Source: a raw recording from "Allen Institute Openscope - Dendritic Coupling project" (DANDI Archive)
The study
Awake, head-fixed mice free to run on a wheel watched Gabor-patch sequences or natural movies to which they had been habituated and whose patterns were violated in later sessions. A dual-beam two-photon mesoscope imaged two depths at once, to test whether coupling between apical dendrites and somata depends on how well visual input matches predictions.

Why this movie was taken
It is one recording of many, not chosen for what it shows. Male mouse 634402 (Cux2-CreERT2;Camk2a-tTA;Ai93, 141 days old), posteromedial visual area, GCaMP6f in layer 2/3 pyramidal neurons (brighter when calcium rises with activity). Left panel: nominal 50 µm, aimed at apical dendrites, may include upper somata. Right: nominal 166 µm, aimed at cell bodies. Bright cells can ghost at the same spot in the other panel. Gabor sequences ('rotate' block; four 0.3 s images, then 0.3 s blank) run throughout; violating sequences at 7.8-10.5 and 28.8-31.5 s. Recorded running speed is 0 cm/s throughout. The 160 frames span 0-50.17 s; each averages 3 raw frames (9.5 Hz), about 0.3 s, blurring faster changes. Motion-corrected and denoised by the authors; contrast fixed separately per panel; trimmed and shrunk; scale unrecorded.

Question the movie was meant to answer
Does activity in either plane change over time, is it related between planes, and does it differ between regular and violating sequences?

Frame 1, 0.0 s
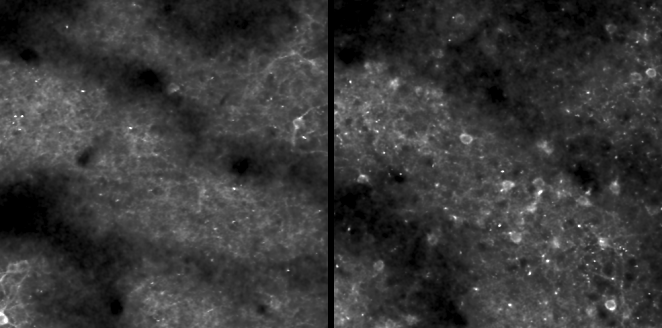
Layer 2/3 pyramidal neurons of a higher visual area are being sampled at two levels. Their basal dendrites and somata receive much of the feedforward and local input, while their apical tufts, near the pia, receive much of the long-range feedback. In other work, tuft and soma are often coactive (shown in layer 5 of awake mouse V1, PMC6974354), but dendrites can also generate local events. The experiment asks whether that coupling changes when a learned Gabor sequence is violated, in a mouse that is sitting still.

In the shallow plane, GCaMP6f fills a dense mesh of fine processes, probably mostly tuft dendrites with some axons. A few brighter branching neurons stand out, including a cell body with two thick processes below a set of arching branches and a very bright multipolar cell in one corner, so this plane is not purely dendritic. In the deep plane, pyramidal somata appear as rings because the indicator is largely excluded from the nucleus; the small bright puncta are probably spines, boutons or dendrites cut in cross-section, though some may be autofluorescent. Broad dark bands in both planes are probably shadows of surface vessels.

Regular sequences are running. Only a few somata and branches are bright, which fits sparse activity, but one frame cannot separate calcium from high indicator expression; this is the baseline.

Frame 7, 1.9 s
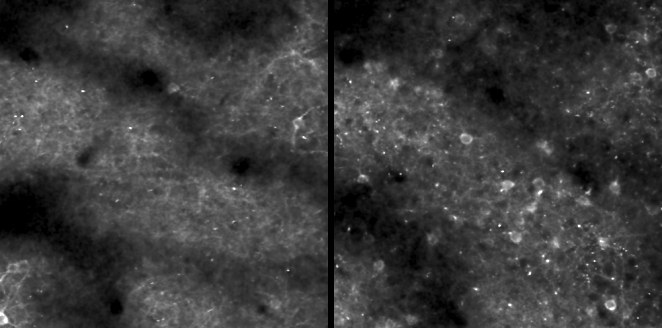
One set of shallow dendrites takes up calcium just as a second or third familiar sequence begins. Between 1.6 and 1.9 s one limb of the arching branches brightens by roughly 40%, their apex by about 20%, and the surrounding fine mesh lights with them, while the cell body with two thick processes below stays level. The rise is confined to this arbor and its immediate neighbourhood, so a focal shift is unlikely; a dendritic event, a back-propagating spike or local axonal input could each produce it.

The deep plane offers no clear partner. Its bright ring-shaped somata and puncta hold nearly the same brightness; only a soma in the bright cluster brightens slightly. Both planes' diffuse mesh rises by a few percent in the same frame, probably summed calcium in many weakly labelled processes.

Most structures therefore stay steady, which helps with the ambiguity of the first frame. GCaMP6f signals from brief firing usually fade within about a second, so cells that stay bright probably have high indicator expression or raised resting calcium. Small or single-spike responses could still be lost to averaging and denoising. One shallow event without a deep match cannot show coupling.

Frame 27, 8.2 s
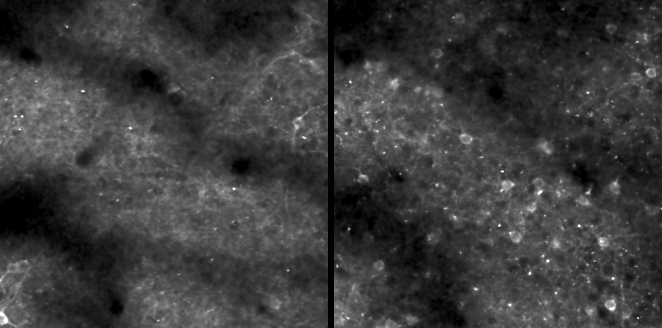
Several cells and processes show brief calcium rises on a mostly quiet background. The arching branches are back near baseline by 2.8 s, as expected for a short event. A dim deep-plane soma beside the dark vessel band brightens for one frame at 2.5 s. At 6.3-6.6 s the very bright multipolar cell in the shallow plane's corner brightens by nearly 20%, its dark centre fills, and its processes become clearer with it, so spikes in that cell probably carried calcium outward.

The first violating sequence starts at 7.8 s. By 8.2 s the diffuse mesh has risen about 4-5% in both planes, while the bright puncta hardly change, which fits calcium summed over many fine processes better than a change in focus or light. A beaded shallow process beside the two-process neuron and one deep bead rise sharply in the same frame. The altered image is probably the fourth, as in related work (PMC10860604), so this response would precede it and follow the ordinary first image.

A few beads beside a deep soma fade over several seconds, but most puncta hold steady. Both planes rise together, yet light leaking between them could contribute.

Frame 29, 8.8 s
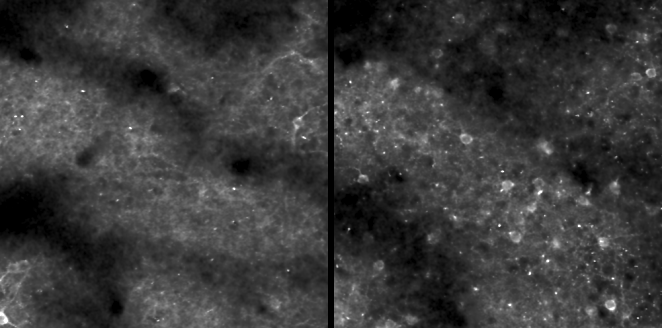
The brief neuropil rise at the start of the violating sequence is now decaying in both planes. The fine mesh loses about 5% in the shallow plane and 4% in the deep plane between 8.2 and 8.8 s, in two roughly equal steps, and returns to its level before 8 s. Bright puncta and the two-process neuron lose almost nothing beyond that diffuse background. Many weakly labelled dendrites and axons contribute to the mesh, so their summed calcium is probably falling; a focal shift or altered absorption by blood should also have dimmed the puncta. The beaded process beside the two-process neuron fades over the same interval.

In the deep plane the bright ring-shaped somata stay level, but a diffuse star-shaped profile rises modestly by 8.8 s while the mesh around it dims. In related work with these Gabor sequences the fourth image is the altered one (PMC10860604). If that holds here, it started at about 8.7 s, so this small rise could be an early response to it, although a regular fourth image might evoke the same. One event cannot decide.

No soma and tuft are identified as one cell, so coupling cannot be tested here.

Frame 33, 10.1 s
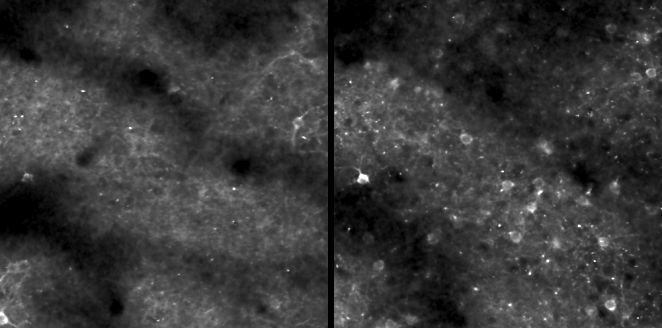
A deep-plane pyramidal neuron at the edge of a dark vessel band fires the first strong somatic transient, probably a short burst of spikes. Its dim soma brightens sharply between 9.5 and 9.8 s and stays bright at 10.1 s, while its two thin processes light up with it, as expected if spikes carry calcium into proximal dendrites. The matching spot in the shallow plane is probably this cell's ghost, so it is not evidence for tuft-soma coupling.

It is not alone. A soma in the bright deep cluster brightens modestly at 9.8 s, and a deep cell near the far edge of the panel rises by about half, peaking at 10.1 s, while another ring-shaped cell dims. In the shallow plane, a beaded process beside the two-process neuron brightens at 9.5 and 9.8 s and fades by 10.1 s, while that neuron's soma barely changes. It lies far from the bursting soma's ghost position, so shared input to separate cells is more likely than one neuron's tuft and soma.

The second violating sequence began at about 9.3 s, and its fourth image was due only at about 10.2 s. The somatic rise therefore follows the ordinary first image and need not be a response to the violation.

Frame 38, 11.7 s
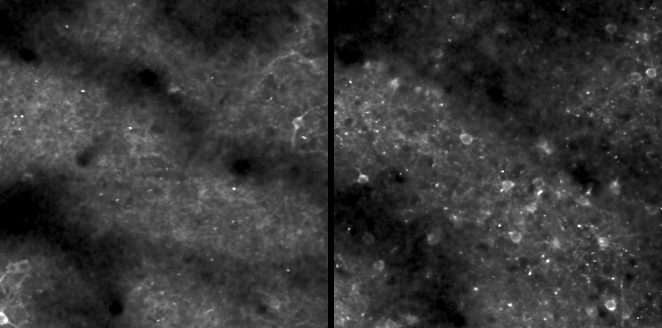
The deep-plane neuron that fired is now clearing its calcium. Its soma is already slightly dimmer by 10.4 s, falls most by about 11 s and then fades more slowly, ending as a modestly bright cell with its thin process still visible. This decay over about a second fits a short burst followed by little further firing: pumps and exchangers probably remove calcium while GCaMP6f releases it. The fall starts before regular sequences resume at 10.5 s, so their return did not cause it. The matching shallow-plane spot fades in step and nearly vanishes, which strengthens the ghost interpretation.

The star-shaped deep profile rises again for about one frame at 10.4 s. Its two peaks, 8.8 and 10.4 s, each follow the expected onset of a fourth image by 0.1-0.2 s, so a response to the altered images is possible, though regular fourth images have yet to be ruled out.

Meanwhile fluorescence falls by about 6% across both planes, in bright steady puncta as well as mesh. Such a uniform loss is more likely altered blood absorption, a slight focal shift or illumination than falling calcium, so this parallel change is not evidence of coupling.

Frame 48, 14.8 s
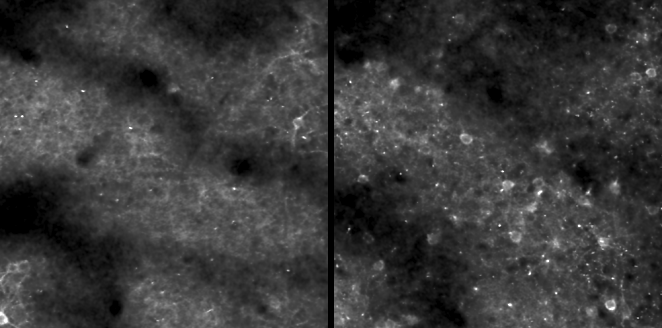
The deep-plane neuron that fired during the violations fires again, now during familiar sequences, so its activity does not require a violation. Its soma brightens sharply between 12.3 and 12.6 s, is already dimmer at 13.3 s and falls below its 11.7 s level by 13.9 s, as expected when a brief burst is followed by calcium clearance. A soma in the bright cluster rises in the same frame, peaks one frame later at 12.9 s and fades by 13.9 s. The two also rose together at 9.8 s, which makes shared input more plausible than chance.

Counting 1.5 s cycles, both transients of the first neuron began just after a sequence onset (about 9.3 and 12.3 s), but it stayed quiet at the onsets between and after, so any such drive is unreliable.

At 14.2 s a short shallow neurite flashes for about one frame, with a weaker rise in a second shallow spot, and a compact deep profile brightens at the same moment. None of the shallow spots lies at the deep profile's own position, so ghosting does not explain the match. The deep profile may be an apical dendrite in cross-section with its tuft branches above, but one coincidence and no traced link leave this tentative. By 14.8 s one limb of the arching branches also brightens modestly.

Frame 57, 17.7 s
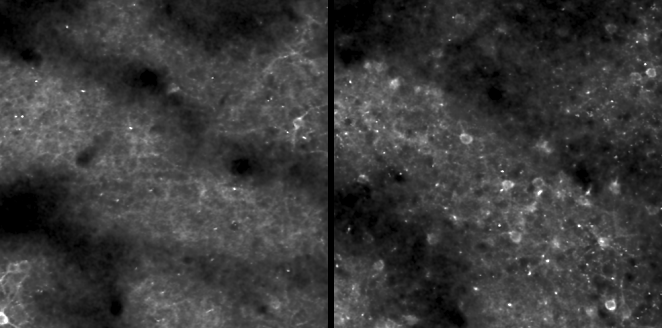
No new somatic burst is clear in the deep plane over about two familiar sequences, so these layer 2/3 neurons return to mostly sparse, steady signalling. The pair that fired near 12.6 s stays quiet. Several ring-shaped somata dim gradually, including the earlier burster beside the dark band, although the diffuse mesh in both planes recovers by about 3% from its earlier loss. Falling calcium could explain one cell, but scattered somata fading together suggests that the sampled depth is shifting slightly.

The shallow plane partly supports that reading: near the two-process neuron, a punctum becomes visible by about 16.4 s and persists, and a small dark-centred profile emerges elsewhere in the mesh. A brief calcium transient would probably have begun to fade. Other changes are brief and local: the arching limb that brightened at 14.8 s fades by about 15.8 s, and a rounded cell beside a vessel rises by about 10% at 15.8 s and is down again by 16.7 s. These are probably small calcium events.

Slow changes shared by both planes could therefore reflect slight brain movement or blood absorption, which can change without running, and are not evidence of tuft-soma coupling.

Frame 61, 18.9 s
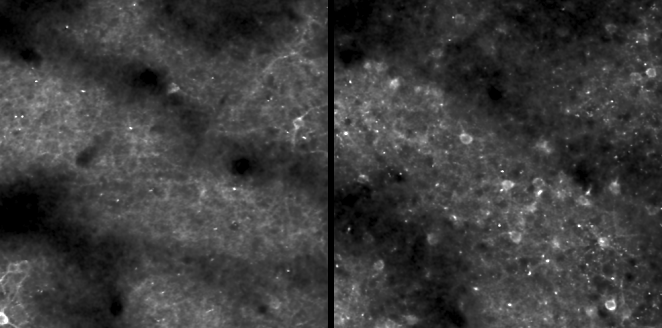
Neuropil and a few shallow cells brighten together during a regular sequence, about 0.6 s after it began. Between 18.6 and 18.9 s the diffuse mesh rises about 4% in both planes, well above its usual flicker, while bright puncta rise little beyond that background, so summed calcium in many fine processes is the likely source.

In the shallow plane, the rounded cell beside a vessel brightens by about a fifth, with more of its outline showing, and a compact bright spot at the panel's edge rises by a similar amount in the same frame. Two separate structures rising together make calcium more plausible than movement of the vessel-side cell alone. In the deep plane, a small punctum near the panel's inner edge rises by nearly half, with a fine process faintly visible beside it; it is probably a dendrite or axon cut in cross-section. Most deep somata hold steady. Fine processes radiating from one bright cell become a little clearer from about 18.3 s, while its soma changes little.

Light leaking between planes could contribute to the shared neuropil rise, and no soma and tuft are identified as one cell, so coupling is not tested. No violation is present.

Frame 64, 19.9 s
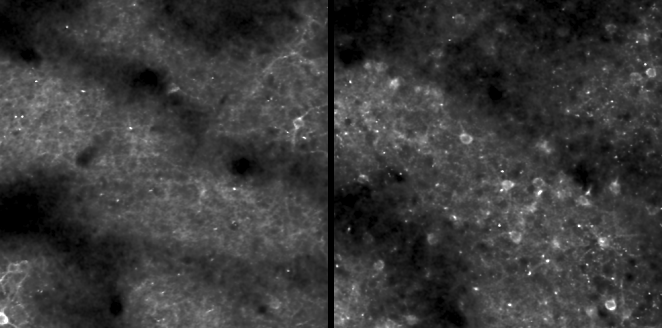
The structures that brightened at 18.9 s lose their calcium within about a second. The vessel-side cell is still bright at 19.2 s and close to baseline by 19.9 s; the shallow spot at the panel's edge falls with it, and the deep punctum near the inner edge has lost most of its rise by 19.2 s. The diffuse mesh drops by about 4% in both planes at 19.6 s, returning to its earlier level. Short events that end together across separate structures fit calcium clearance after shared input.

The vessel-side cell's outline shrinks as it dims, so a small movement remains possible for that cell. The two-process neuron, its neighbouring punctum and the dark-centred profile persist, which makes a large shift unlikely.

In the deep plane most somata hold steady, and the radiating cell keeps its fine processes visible, so their clearer appearance did not behave like a short burst. Regular sequences continue. No somatic burst accompanies the shallow changes, and the planes share mainly a diffuse neuropil signal that leakage between them could exaggerate, so there is still no evidence that one cell's tuft and soma are coupled.

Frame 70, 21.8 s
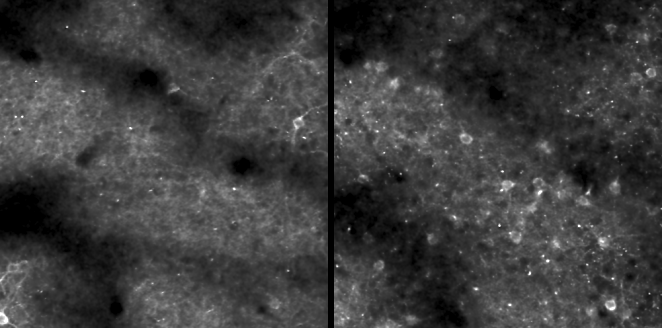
The shallow two-process neuron fires, its first clear somatic transient. Its soma brightens by about a fifth between 21.1 and 21.5 s and stays bright at 21.8 s, and its lower thick process brightens with it, as expected if spikes carry calcium into proximal dendrites. Nearby puncta and the arching branches barely change, so a focal shift cannot explain it. The sequence had begun at about 21.3 s, so the rise is early in a regular sequence, and no violation is needed.

In the deep plane, one of two blurred somata near the inner edge brightens over the same 0.6 s, most at 21.8 s. The two cells lie far apart and do not overlie each other, so shared input or chance is more likely than one neuron seen at two depths. The diffuse mesh also rises by about 4% in both planes at 21.5 s.

The deep cell with radiating processes quiets slightly: its soma and processes are clear at about 20.8 s and a little weaker by 21.8 s, a change of only a few percent that could be calcium or focus. Most other somata hold steady. A shallow soma can thus be active by itself in the plane meant for dendrites, which must be kept apart from tuft signals.

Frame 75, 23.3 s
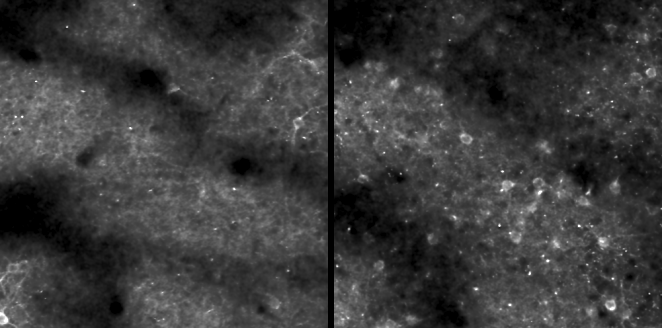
The shallow two-process neuron has cleared its calcium. Its soma drops from about 20% above baseline at 21.8 s to near baseline at 22.1 s, then stays almost level, so it again looks like a thin ring with weaker processes. This fast fall after a rise of about half a second fits a short burst rather than a slow drift in focus. The deep soma near the inner edge that brightened at the same time falls equally fast by 22.4 s; it and its blurred partner then fade a little further, with no new burst.

Other shallow structures change modestly. One limb of the arching branches becomes slightly clearer at 23.0 s, by only about 6%. The compact spot at the panel's edge rises more clearly at 23.0 s, and the vessel-side cell has become gradually brighter, reaching about 25% above its usual level near 22.4 s. Slowly rising resting calcium could do this, as could a small depth change.

The brightest deep rings hold steady. The two planes shared one brief moment of activity, but in cells that lie far apart, so it supports common input or coincidence and does not test soma-dendrite coupling.

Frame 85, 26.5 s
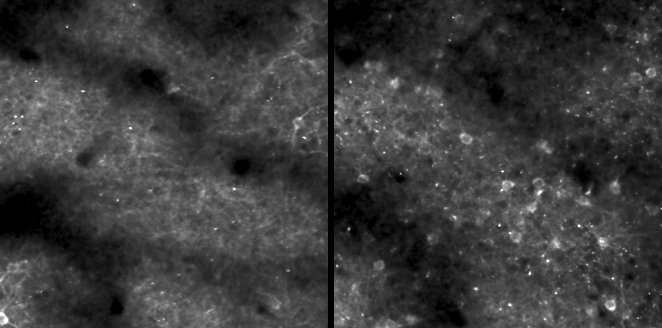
The vessel-side shallow cell fires off another brief rise during regular sequences, and the compact spot at the panel's edge rises with it. The cell brightens between 23.3 and 24.0 s, with more of its outline showing, and is down by 24.3 s. The edge spot brightens more strongly in the same frame and is mostly down by 24.6 s. Both also rose together at 18.9 s, while nearby puncta stayed much the same. This repeated pairing of two separated structures makes calcium more likely than movement of the vessel-side cell alone, and could reflect one neuron's branches or shared input. The two joint events fall at different points in the 1.5 s cycle, so they show no link to one image. Afterwards the vessel-side cell stays about 15-20% above its earlier level.

The two-process neuron's soma and the arching branches look softer by 26.5 s. In the deep plane, a bright process in the somatic cluster rises by about a tenth at 23.7 s, slightly before the shallow peak, while one soma near the inner edge regains a clearer ring and another fades. Slow, opposite changes could be resting calcium or a slight tilt in focus. No deep somatic burst accompanies the shallow rise, so coupling remains untested.

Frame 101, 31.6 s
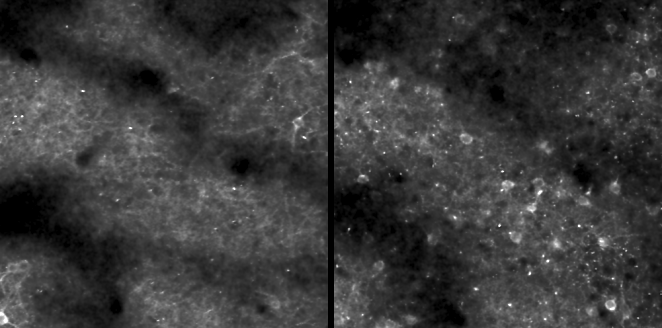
A deep-plane pyramidal neuron below the bright somatic cluster fires before the second violating block, so its response was not triggered by it. Its blurred soma is clearly brighter by 27.5 s, peaks at about 28.4 s and fades through 30.0 s as calcium clears. A compact deep profile with a thin process peaks with it, and another deep punctum flares at 27.5 s. In the shallow plane, the spot at the neuron's own position is probably a ghost, but the beaded process beside the two-process neuron (27.8 s) and a small profile beside the ghost (28.1 s) also brighten. These could be shared input or untraced branches.

Violations start at 28.8 s. The neuron at the dark band's edge rises modestly at 29.3 s, and a soma in the cluster at 29.3 and 30.6 s. Shallow profiles then light together at 30.9 s: a compact one in the mesh, a patch beside a small vessel and a short neurite. All begin before the fourth images, due at about 29.7 and 31.2 s, so none is a clear response to an altered image. The star-shaped deep profile that rose at such times in the first block stays flat.

Fading of the arching side branch and vessel-side cell by 31.6 s may include a small depth shift.

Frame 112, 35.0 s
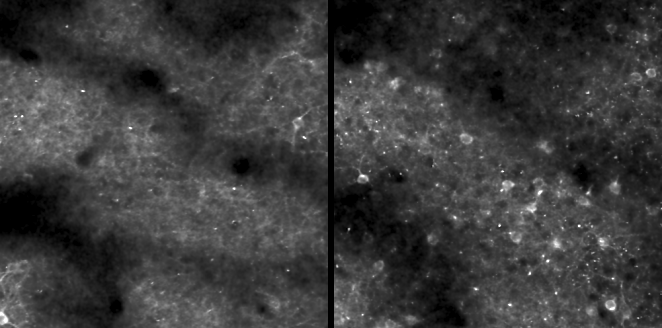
Three deep-plane neurons begin to fire together during regular sequences, about 3.5 s after the violating block ended. The neuron at the edge of the dark band, which fired near 9.8 and 12.6 s and is recognisable by its position and branching process, brightens by about half between 34.7 and 35.0 s, with its thin process also lit, as expected if spikes carry calcium into a proximal dendrite. A soma in the bright cluster and the neuron below it each rise by about 20-30% in the same frame. Counting 1.5 s cycles, a sequence began at about 34.8 s, so this joint start fits drive by its first image, but the onset at 33.3 s evoked nothing similar.

The faint patch at the matching shallow position is probably ghosting. Elsewhere in the shallow plane, the compact mesh profile lights again for about one frame at 32.5 s, with the deep burster dim, and a punctum near the panel's edge is bright at 33.4-33.8 s and nearly back by 34.4 s while neighbouring puncta hold steady. These are probably local dendritic or axonal calcium rises without a somatic partner in view. The deep radiating cell's fine processes soften, consistent with a drifting focus. Coupling remains untested.

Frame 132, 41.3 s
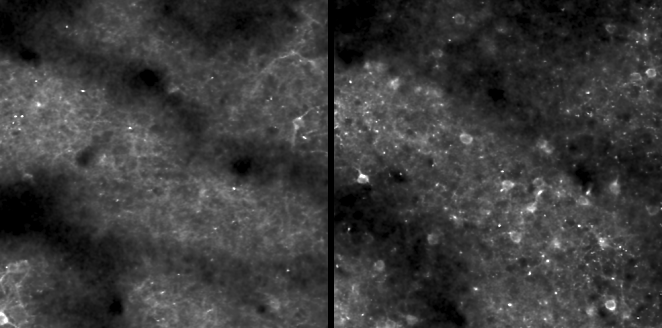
Deep neurons fire in repeated, partly shared bursts during familiar sequences. The neuron at the dark band's edge, the cluster soma and the neuron below it all peak at 35.3 s; the first two peak together again at 38.2 s, and the edge neuron once more at 41.3 s, with its process lit. The cluster soma also bursts alone near 40.7 s. Each edge-neuron burst is clearing within about a second, while steady neighbours argue against focus drift. Sequences began near 34.8, 37.8 and 40.8 s, so these three peaks come 0.4-0.5 s into a sequence, plausible for drive by its first image, although other onsets evoked none.

In the shallow plane, the beaded process beside the two-process neuron brightens at 35.3 and 38.2 s, far from either soma's ghost position, so input shared across planes is likely. At 38.2 s a process of the corner multipolar cell also lights. At 40.1 s two shallow spots brighten with the same compact deep profile that rose with shallow neurites at 14.2 s. That repeat is the best sign so far of one dendrite seen at two depths, though no connection is traced. The compact mesh profile and vessel-side patch light at 41.3 s; they had also lit at 30.9 s without a strong somatic burst.

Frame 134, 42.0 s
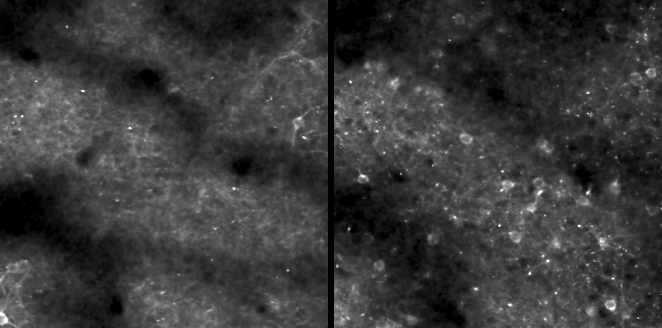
The bursting deep-plane neuron at the edge of the dark band clears its calcium again, during the later images of a familiar sequence. Its soma and thin process are already weaker at 41.7 s and fall further by 42.0 s, leaving a modest ring. A fall within about 0.7 s suits GCaMP6f after a short burst, and steady neighbouring somata argue against a focus shift.

The shallow compact profile and the patch beside the small vessel fade over the same interval, becoming barely distinguishable from the mesh, while bright puncta close to them hold steady. This supports a brief calcium rise in dendrites or axons. The shallow spot directly matching the deep neuron weakens too, as a ghost would.

The compact profile lies away from that ghost position and fades with the soma, but their pairing is weak. The profile had lit at 30.9 and 32.5 s, when the deep neuron was at or near baseline, and stayed dark during the neuron's strong bursts at 35.3 and 38.2 s. It shares its 30.9 and 41.3 s events more consistently with the vessel-side patch. Coincidence or occasional common input therefore fits better than this soma's own tuft. No violation was needed.

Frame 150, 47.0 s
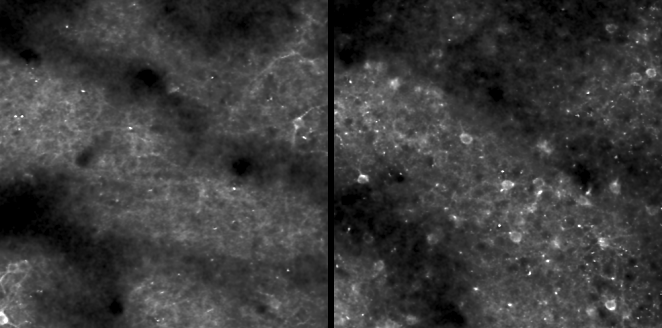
The deep-plane neuron at the edge of the dark band fires at least three more bursts during regular sequences, more than 10 s after the last violation. Its soma and thin branching process are bright at 42.9-43.2 s, much weaker by 43.9 s and low at 44.5 s. They are bright again at 45.4 s, dip at 46.1 s, rebound at 46.4-46.7 s to nearly the same level and are falling at 47.0 s. The rebound means calcium entered again before the previous burst had been cleared. Counting 1.5 s cycles, these bursts peak about 0.6, 0.1 and 1.1-1.4 s after sequence onsets. The first resembles earlier bursts, the others do not, so sequence timing is at most a partial influence and internally driven firing is likely too.

A soma in the bright cluster rises slightly at 42.9-43.2 s and then fades gradually, with no rise at 45.4 or 46.4 s, so the two neurons' earlier shared activity is loosening.

In the shallow plane, the patch at the burster's own position brightens at 42.9 s, as a ghost would, and more weakly at 45.4 s. The compact mesh profile stays dark with every burst, which argues against its being this neuron's tuft. A brief or weak tuft signal could still be missed.

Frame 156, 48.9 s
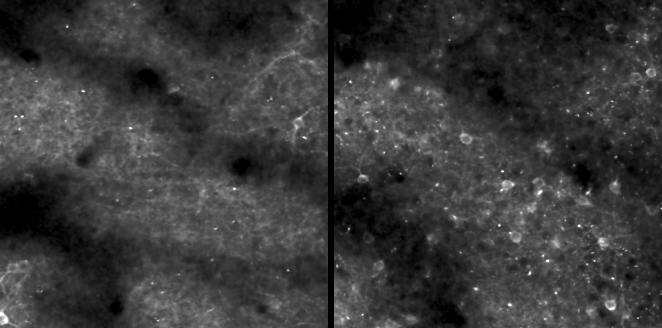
The bursting deep-plane neuron at the edge of the dark band falls quiet again during regular sequences. Its soma is still fairly bright at 47.0 s, loses most of that brightness by about 48.0 s and stays a modest ring through 48.9 s, with its thin process still faintly traceable. The lack of a clear rebound fits calcium clearance after the last burst. By the 1.5 s count, a sequence began near 48.3 s without evoking a burst, so even if sequence onsets favour this cell's firing they do not reliably trigger it. Most neighbouring somata hold steady.

In the shallow plane, the neuropil mesh dims slightly and diffusely while its bright puncta persist. Summed calcium in many weakly labelled dendrites and axons may be falling, but a small change in blood absorption or focus could do the same. No traceable branch fades with the soma, so this parallel decline does not demonstrate tuft-soma coupling.

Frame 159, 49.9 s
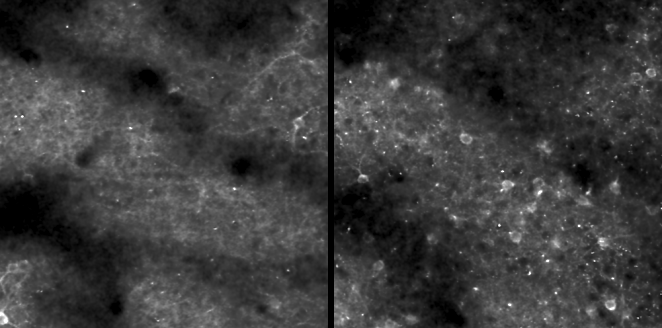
Layer 2/3 signalling stays sparse in this second, with no clear new transient in either plane during regular sequences. The deep neuron that had been bursting keeps a modest ring and a thin process, at most slightly clearer by 49.9 s, which is too small a change to call another burst. Most other somata hold steady. The shallow mesh varies diffusely around unchanged puncta, recovering its earlier slight loss, so that dimming did not develop into a lasting decline.

Up to here, the strongest changes have been in single cells or small groups: a few deep somata that sometimes burst together, two bright shallow neurons that each fired once, and brief flashes of shallow neurites. Deep bursts occurred during both regular and violating sequences, and two violating blocks are too few to show a preference. The burster's one match with the compact mesh profile did not recur. The deep profile that rose with shallow spots at 14.2 and 40.1 s is a better candidate for one dendrite seen at two depths, but no tuft has been traced to a soma, so coupling is suggested there, not shown.

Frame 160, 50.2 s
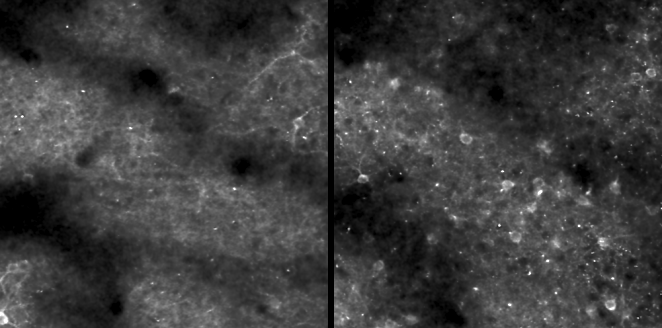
Shallow neuropil lights up broadly in the last third of a second, during a regular sequence. The fine mesh rises about 5%, its largest single step in the movie, and most strongly in the patch around the small vessel. Within it, a thin, slightly bent neurite beside that vessel brightens by about 30%, a second short neurite nearby by more, and one limb and the apex of the arching branches by about 10%. Bright puncta rise little beyond the background and the vessel outline holds, which argues against a focus shift or brighter illumination. Several separate processes probably took up calcium together, from shared input or back-propagating spikes, so a single local dendritic event is too narrow a reading.

The deep mesh rises about 4% in the same frame, without a clear somatic burst; the previously bursting neuron is only slightly brighter. Neuropil in the two planes therefore moves together again, though light leaking between them could contribute. The last sequence began at about 49.8 s, so this rise falls 0.4 s into it. Because the recording stops here, its decay cannot be followed.

